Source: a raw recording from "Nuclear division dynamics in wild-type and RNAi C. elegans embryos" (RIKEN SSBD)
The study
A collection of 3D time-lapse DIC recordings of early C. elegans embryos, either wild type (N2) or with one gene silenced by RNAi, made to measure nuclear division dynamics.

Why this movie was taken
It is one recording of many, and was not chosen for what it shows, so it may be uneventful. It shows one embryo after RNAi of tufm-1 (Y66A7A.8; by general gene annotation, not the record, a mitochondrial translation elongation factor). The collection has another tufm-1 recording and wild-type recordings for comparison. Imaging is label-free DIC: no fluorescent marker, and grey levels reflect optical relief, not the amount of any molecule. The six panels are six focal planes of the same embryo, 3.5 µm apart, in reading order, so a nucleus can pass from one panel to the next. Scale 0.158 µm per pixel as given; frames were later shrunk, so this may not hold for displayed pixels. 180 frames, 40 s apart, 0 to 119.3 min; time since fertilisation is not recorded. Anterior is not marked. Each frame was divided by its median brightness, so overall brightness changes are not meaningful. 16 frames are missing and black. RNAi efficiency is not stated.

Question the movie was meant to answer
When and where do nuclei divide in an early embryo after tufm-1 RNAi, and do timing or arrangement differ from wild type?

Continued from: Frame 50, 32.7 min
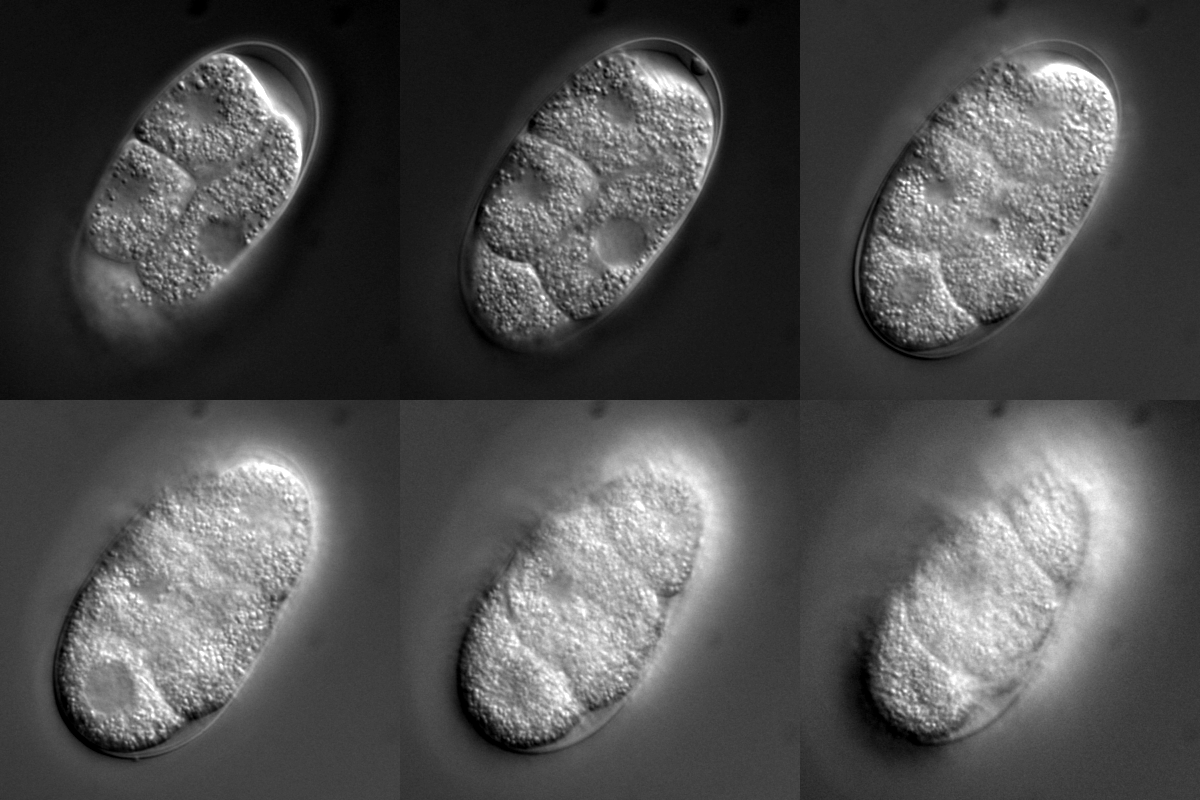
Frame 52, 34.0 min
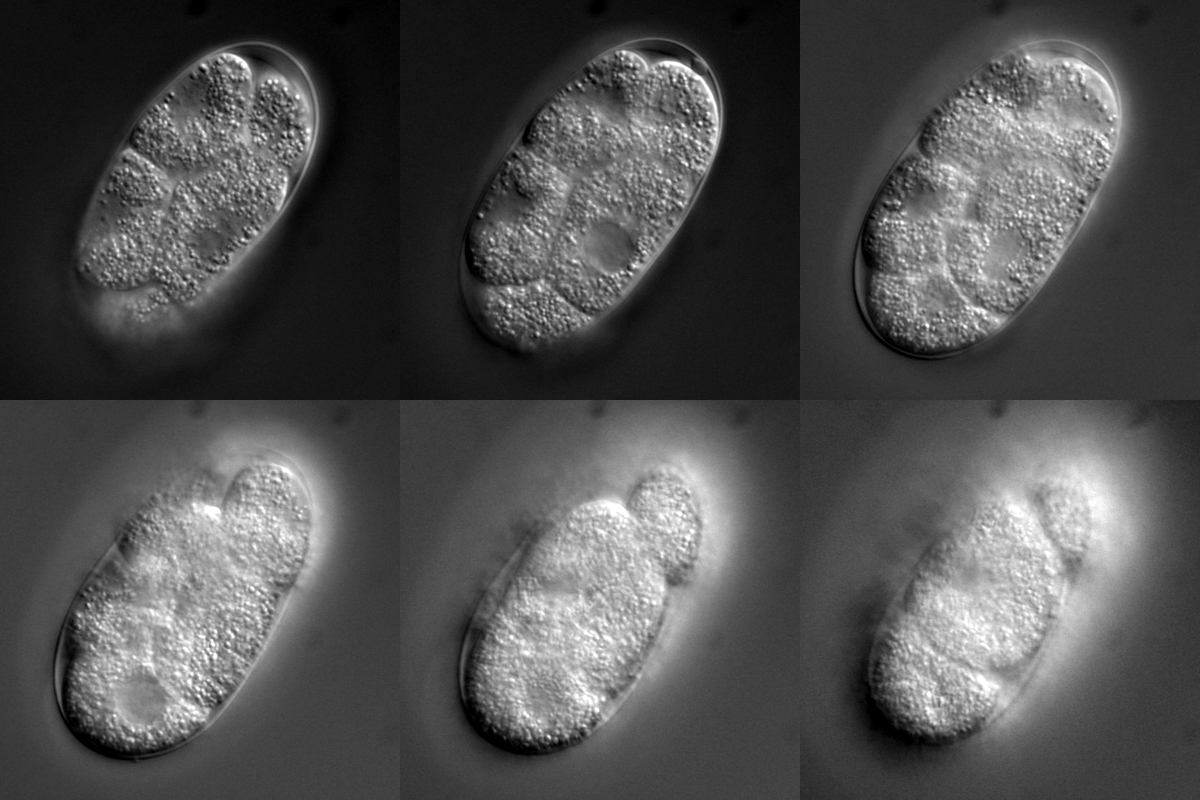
ABa is splitting in two, and ABp is probably close behind. ABa's dent becomes a deep cleft by 33.3 min and separates two lobes by 34.0 min, one mainly in the upper planes and the other bulging at the anterior end in the deeper ones. This supports a spindle running through depth, with the furrow ingressing fast, as expected of an actomyosin ring. ABp lengthens posteriorly and its granules rearrange around a clear patch, but its division plane lies too nearly parallel to the focal planes to confirm a complete membrane.

P2 shifts back across the posterior pole and its boundary with ABp turns crosswise, reversing its earlier dorsal slide. Elongating ABp probably pushes it, although some rolling remains possible.

EMS and P2 keep bounded nuclei, so they now lag AB breakdown by at least 3 min. EMS's nucleus moves deeper, perhaps centring before mitosis. P2 still contacts EMS, where in wild type MOM-2/Wnt signalling helps orient EMS's spindle.

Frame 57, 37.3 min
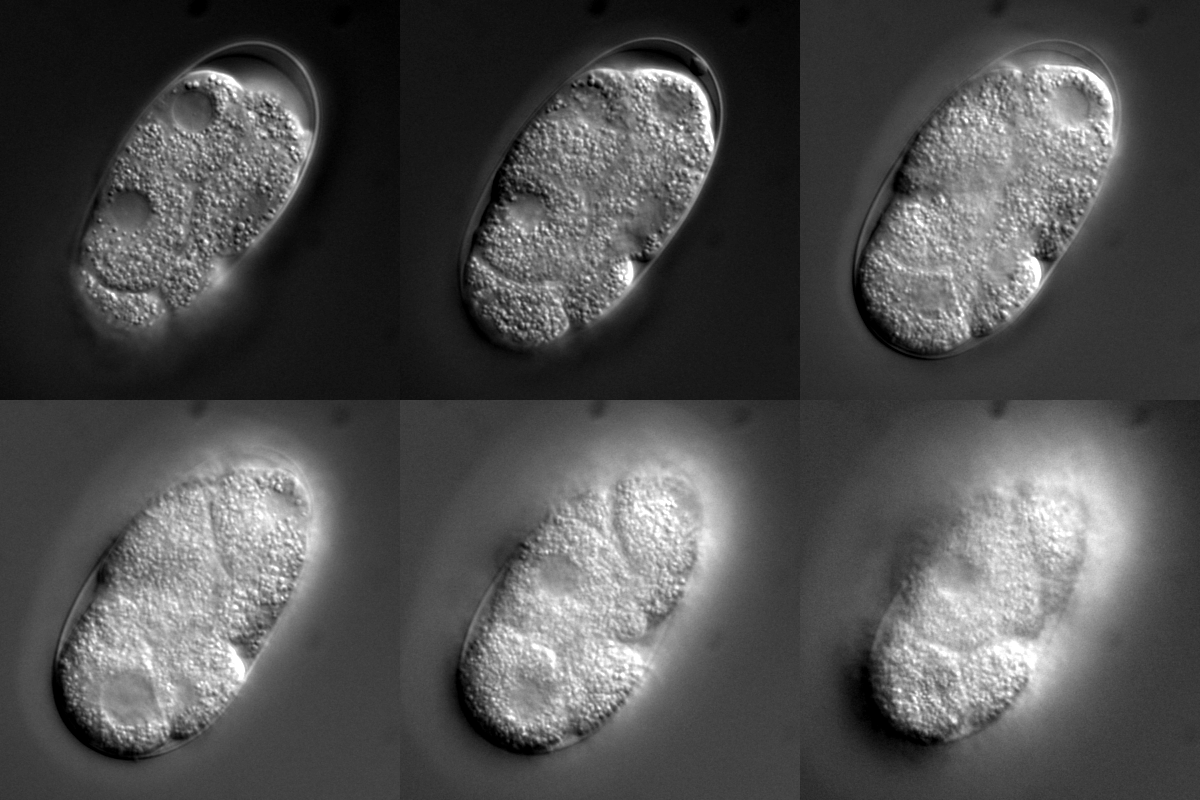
EMS has now followed the AB daughters into mitosis and is cleaving, while P2 still lags. EMS's nucleus is visible at 34.7 min and blurred at 35.3, so its envelope probably broke down near 35 min, about 4–5 min after those of the AB daughters. A ventral notch appears by 36.7 min and deepens by 37.3, setting off a rounded lobe beside P2 that should become E, with MS anterior to it. This fits a spindle aligned roughly with the long axis, as P2's Wnt signal normally ensures, though the cut is not yet complete.

Four AB nuclei re-form and swell from about 35.3–36.0 min. Two lie at different depths in ABp's territory, which makes completed nuclear division there much more secure. The cleft between ABa's daughters shallows and their contacts flatten, probably as cortical tension falls and cadherin adhesion takes over.

P2 keeps a large, bounded nucleus, so the order AB, EMS, P2 survives this RNAi. Any abnormal lag needs wild-type comparison.

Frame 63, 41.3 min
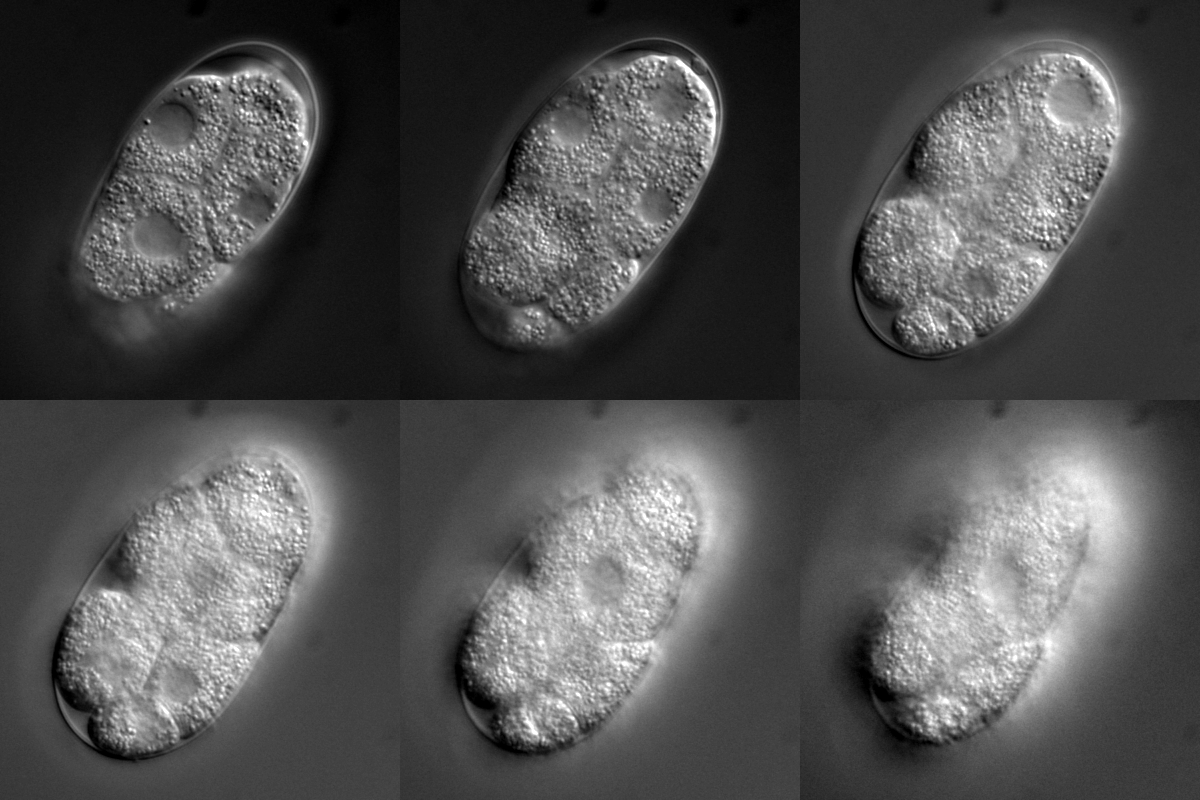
P2 completes this round of divisions last, splitting unequally to bring the embryo to eight cells. Its bounded nucleus persists until 38.7 min and blurs at 39.3, so envelope breakdown comes about 4 min after EMS's. A cleft appears by 40.7 min and cuts off a small posterior cell beside E, presumably the germline precursor P3, from a larger dorsal cell, presumably C. This fits the normal P2 pattern, in which PAR polarity displaces the spindle toward the EMS side. Size asymmetry therefore survives this RNAi, although germline fate itself is not visible.

EMS cleavage looks complete: the MS nucleus re-forms first, as a distinct disc in the anterior ventral daughter by about 38–39 min, and E's is clear by 40.0 min. The four AB nuclei stay large and bounded, so they remain in interphase or early prophase. In both AB pairs the deeper nucleus lies more anterior, perhaps the normal left–right skew.

Dividing P2 and relaxing neighbours probably shift the cells anteriorly, closing the anterior fluid space while a posterior one opens.

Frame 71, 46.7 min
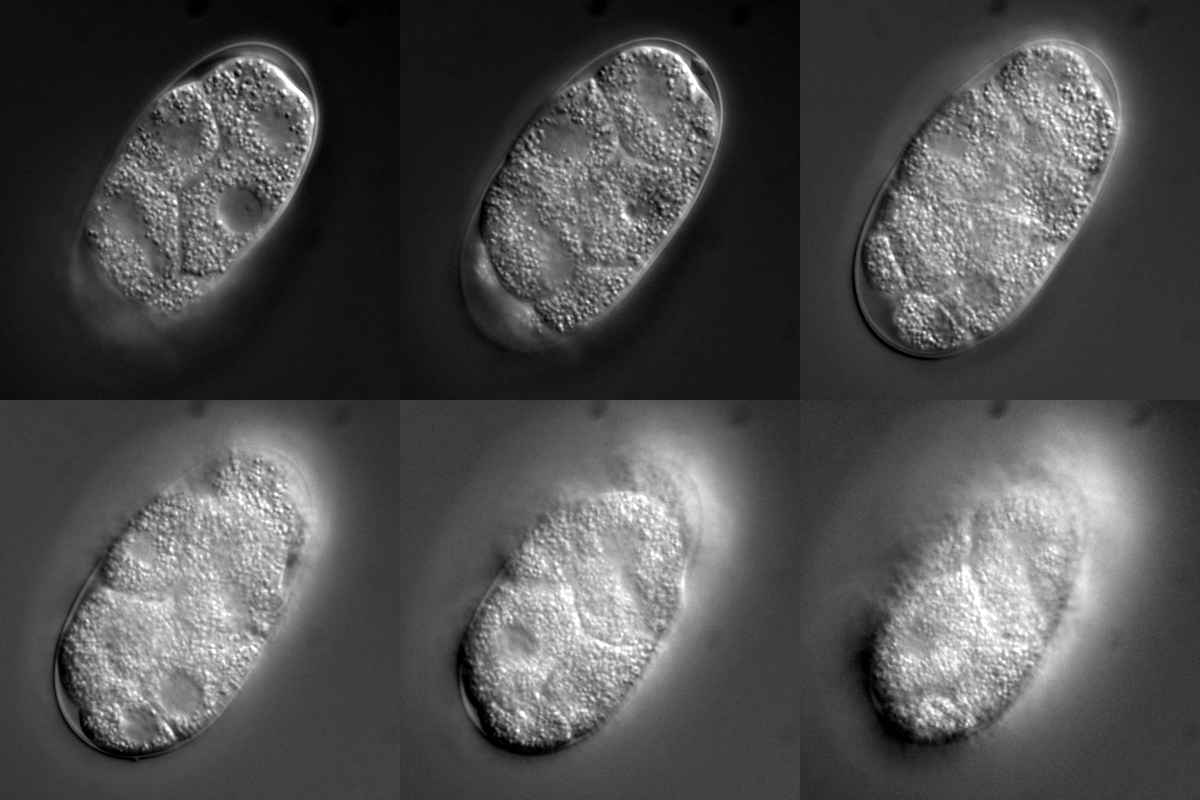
The AB lineage is starting its next mitosis while the other four cells stay in interphase. The AB nuclei remain large and bounded to about 44.7 min. By 46.0–46.7 min, those in the upper planes have become blurred granule-poor patches, and the one in ABp's upper daughter has elongated. ABp's deeper daughter follows the same course: its large round nucleus loses its edge around 45.3 min and is an elongated granule-poor band by 46.0–46.7. All four AB cells therefore probably break down their envelopes within about a minute of each other, near 46 min, roughly 15 min after ABa and ABp did. No AB furrow is certain.

MS keeps a sharp nucleus, E's is enlarging, and nuclei have re-formed in C (clear by 44.7 min) and the small P3, confirming that P2's chromosomes divided. The AB cells therefore still lead.

C relaxes from its rounded mitotic shape, and ABp's upper daughter probably spreads over it. ABa's deeper daughter rises while ABp's deeper daughter sinks, probably through cell rearrangement with some rolling in the shell. This RNAi has not blocked a third round of AB mitotic entry since the zygote divided.

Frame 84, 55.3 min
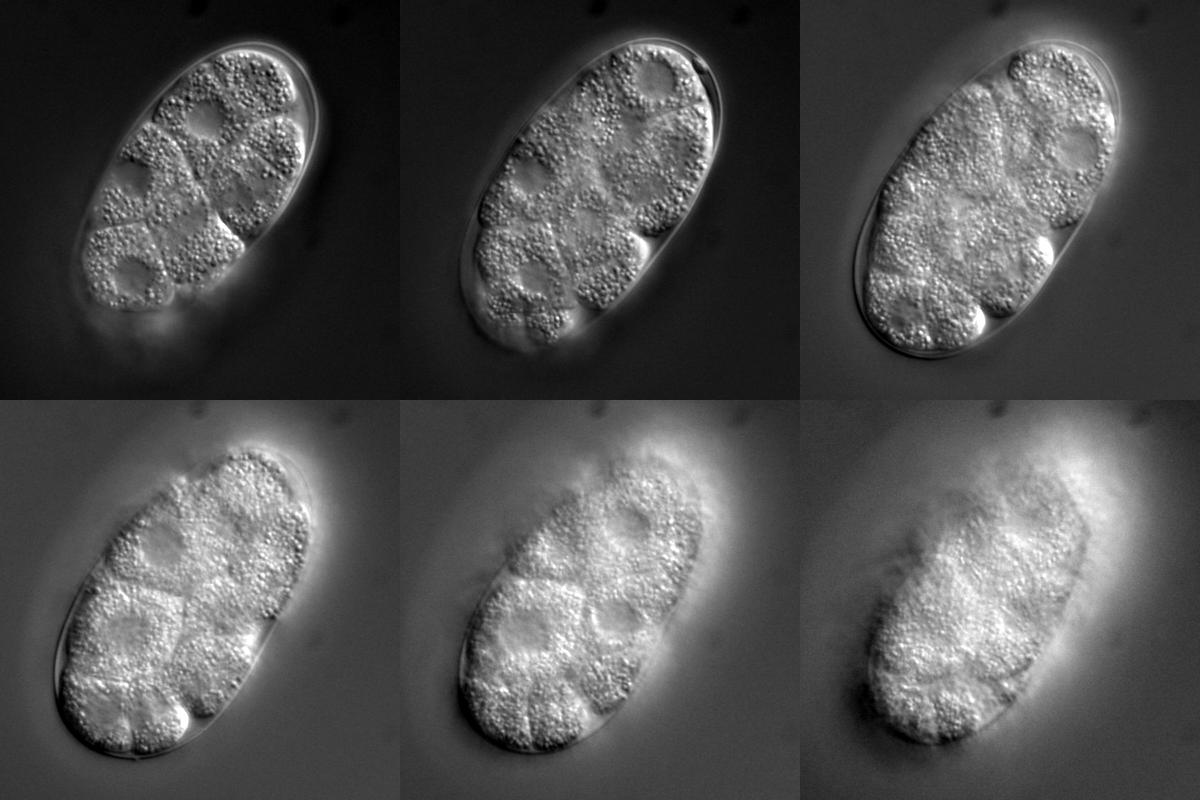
The embryo finishes the AB round and then divides MS and E, keeping the lineage order. The AB cells elongate and bulge into separate lobes at 47.3–48.0 min, as mitotic cortical tension and spindle elongation predict. New membranes split the deeper ABp daughter by 48.7 min, its upper sister is divided by 50.0, and round nuclei reappear from 50.0–51.3. By 55.3 min about eight can be found across the planes, so all four AB cells probably divided.

MS keeps a sharp nucleus to 50.0 min; it fades around 51.3 and is a long granule-poor band by 52.7, consistent with a spindle. A ventral cleft separates its probable daughters, MSa and MSp, by 54.0 min. E follows: its nucleus fades around 53–54 min, and at 55.3 a second ventral cleft nearer the posterior pole most likely splits it into Ea and Ep, though completion is uncertain. That gives roughly 14 cells.

C keeps a large nucleus and P3 a small one, so both still lag. This RNAi has not visibly disrupted the sequence; cycle lengths need wild-type comparison.

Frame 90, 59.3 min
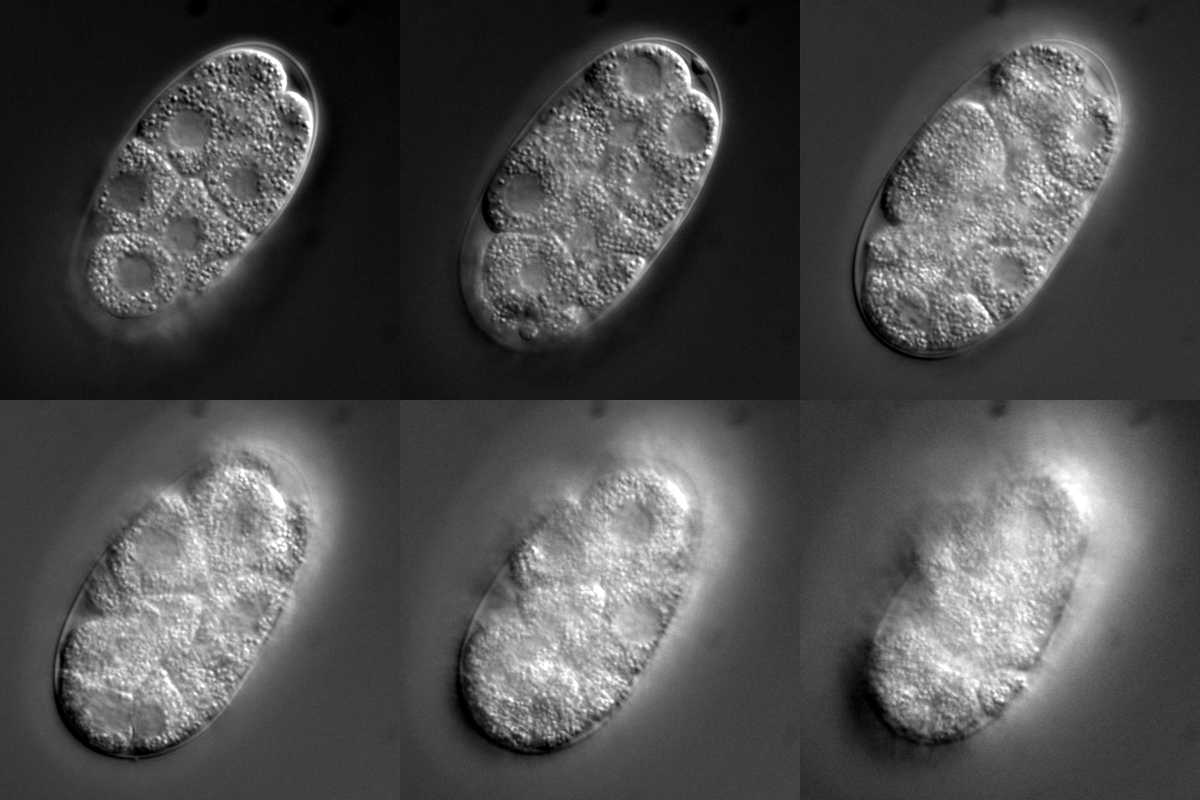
C enters mitosis while the cells that divided before it return to interphase. C's large nucleus is sharp at 56.0 min, fades at 56.7 and is granule-filled by about 57.3, so its envelope probably broke down near 57 min, roughly 3 min after E's nuclear region was lost. By 59.3 min C's outline is irregular and a dorsal notch has opened where it meets an ABp descendant. Mitotic rounding, spindle elongation or early furrowing could explain this; completed cleavage is not visible.

Nuclei sharpen in ventral cells and on both sides of a straight membrane at the posterior pole by 57.3–58.0 min. The pole pair is most likely P3 on the dorsal side and the newborn Ep on the ventral side, with Ea just anterior, which supports completed MS and E divisions. The ventral clefts flatten by about 57.3 min, as expected when cortical tension falls and cadherin contacts spread.

AB descendants keep round nuclei, while their anterior contacts become notched. P3 keeps its bounded nucleus while C divides, so the germline precursor still runs last, as in the normal lineage order.

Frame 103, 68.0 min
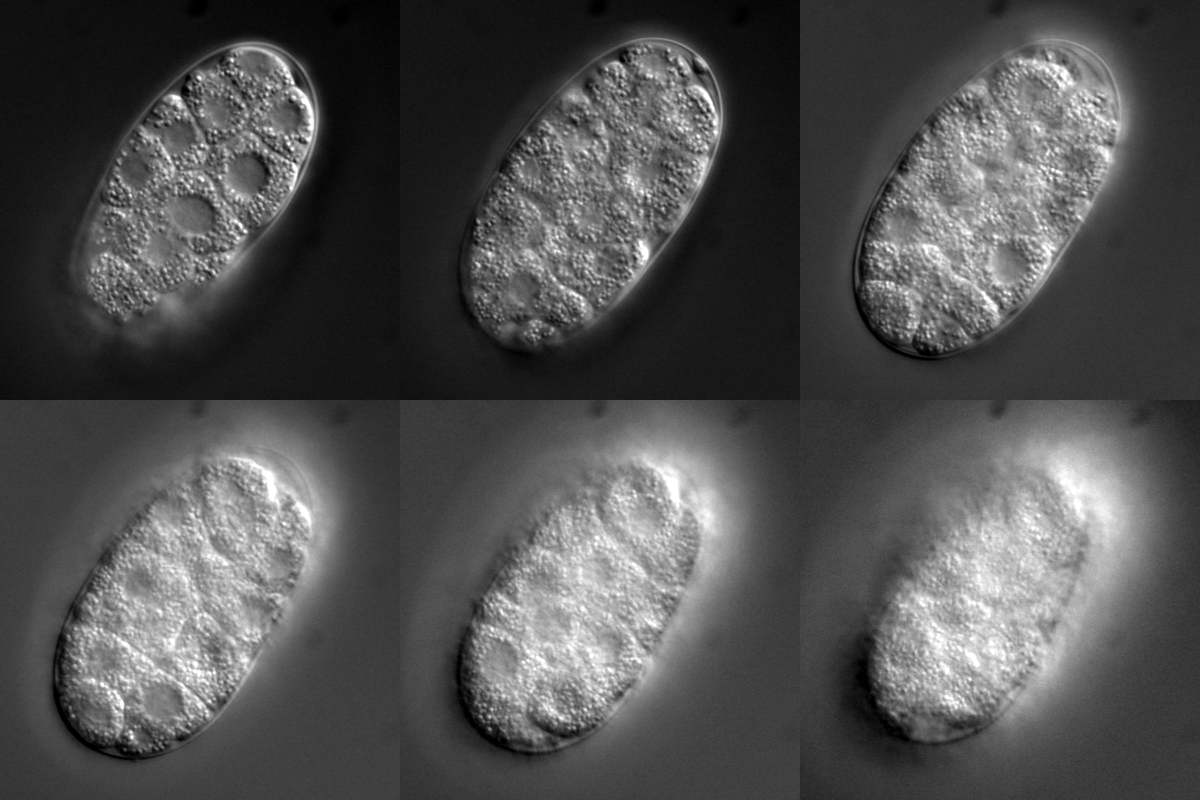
The AB descendants go through another division round, and the germline precursor P3 divides just behind them. Large AB nuclei are still bounded at 60.6 min. Several in the upper planes blur by 62.0–64.0, cells then round and split, and smaller, closely spaced nuclei form by 66.6–68.0. Breakdown near 62–64 min would be about 16–18 min after the previous one. Most of the eight AB cells probably divided, but the deepest planes are too blurred for a count.

C finishes cleaving first: a curved boundary sets off a rounded deep posterior lobe with a new nucleus at 60.0–60.6 min. P3 rounds up at the pole with a sharp nucleus to 63.3 min, loses it by 64.7, shows an elongated clear spindle region at 64.7–65.3, and is cut in two by 66.0–66.6. The cut is unequal: a larger rounded dorsal cell, presumably D, and a small cell at the pole against Ep, presumably P4. P3 thus breaks down about 7 min after C, and its size asymmetry survives this RNAi. These divisions bring the embryo to about 24 cells.

Two ventral cells in the upper planes, probably MSa and MSp, keep large, sharp nuclei throughout, as do the probable Ea and Ep more deeply, so lineage-specific timing survives. The dorsal notches flatten by about 65–68 min, as expected when mitotic tension relaxes and adhesion packs the smaller cells together.

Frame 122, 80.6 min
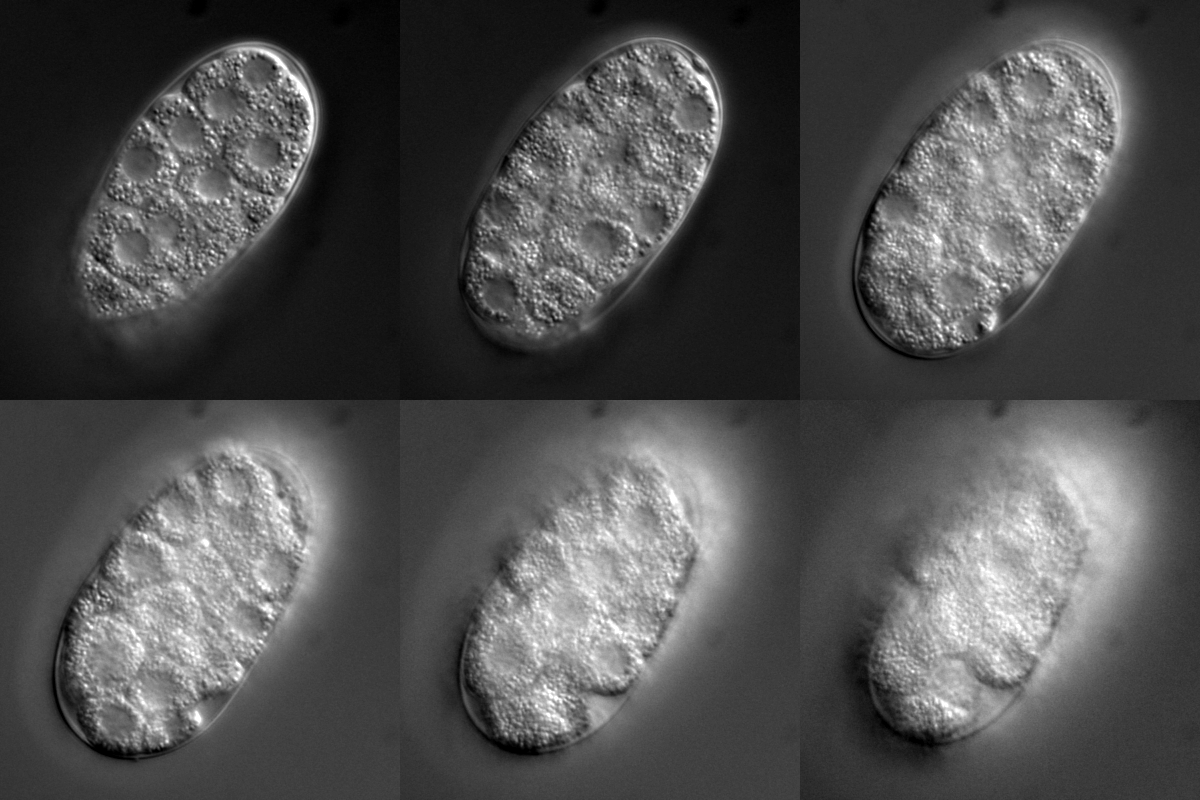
MSa and MSp divide while the AB descendants rest in interphase, and the probable endoderm precursors begin to sink inward. The two large ventral nuclei are sharp to about 71 min and fade at 72.0–72.6; a granule-poor band and then a ventral notch between rounded cells follow at 73.3–74.0. Envelope breakdown near 72 min is about 21 min after MS's. The deep posterior cell with a bright, granule-poor patch at 70.0 min is probably the newborn D: a round nucleus is already bounded in it by about 68.6 min, so this is mitotic exit.

Many AB nuclei remain round at 80.6 min, about 17 min after their last breakdown, with no clear new mitotic wave. AB cycles normally lengthen as embryos age.

From about 75 min a gap opens along the posterior ventral flank and deepens between bulging cells. Over the same minutes the large nucleus of the probable Ea moves away from the ventral surface, from about 7 µm below it at 68–72 min to about 10 µm at 80.6, while staying in the same focal plane; Ep's starts to follow. In wild type, gastrulation starts at the 26-cell stage, shortly after MSa and MSp cleave, when Ea and Ep constrict their outer surfaces and internalise [PMC10081768]. Timing and place fit that, although myosin and apical membranes are not visible and some rolling could contribute.

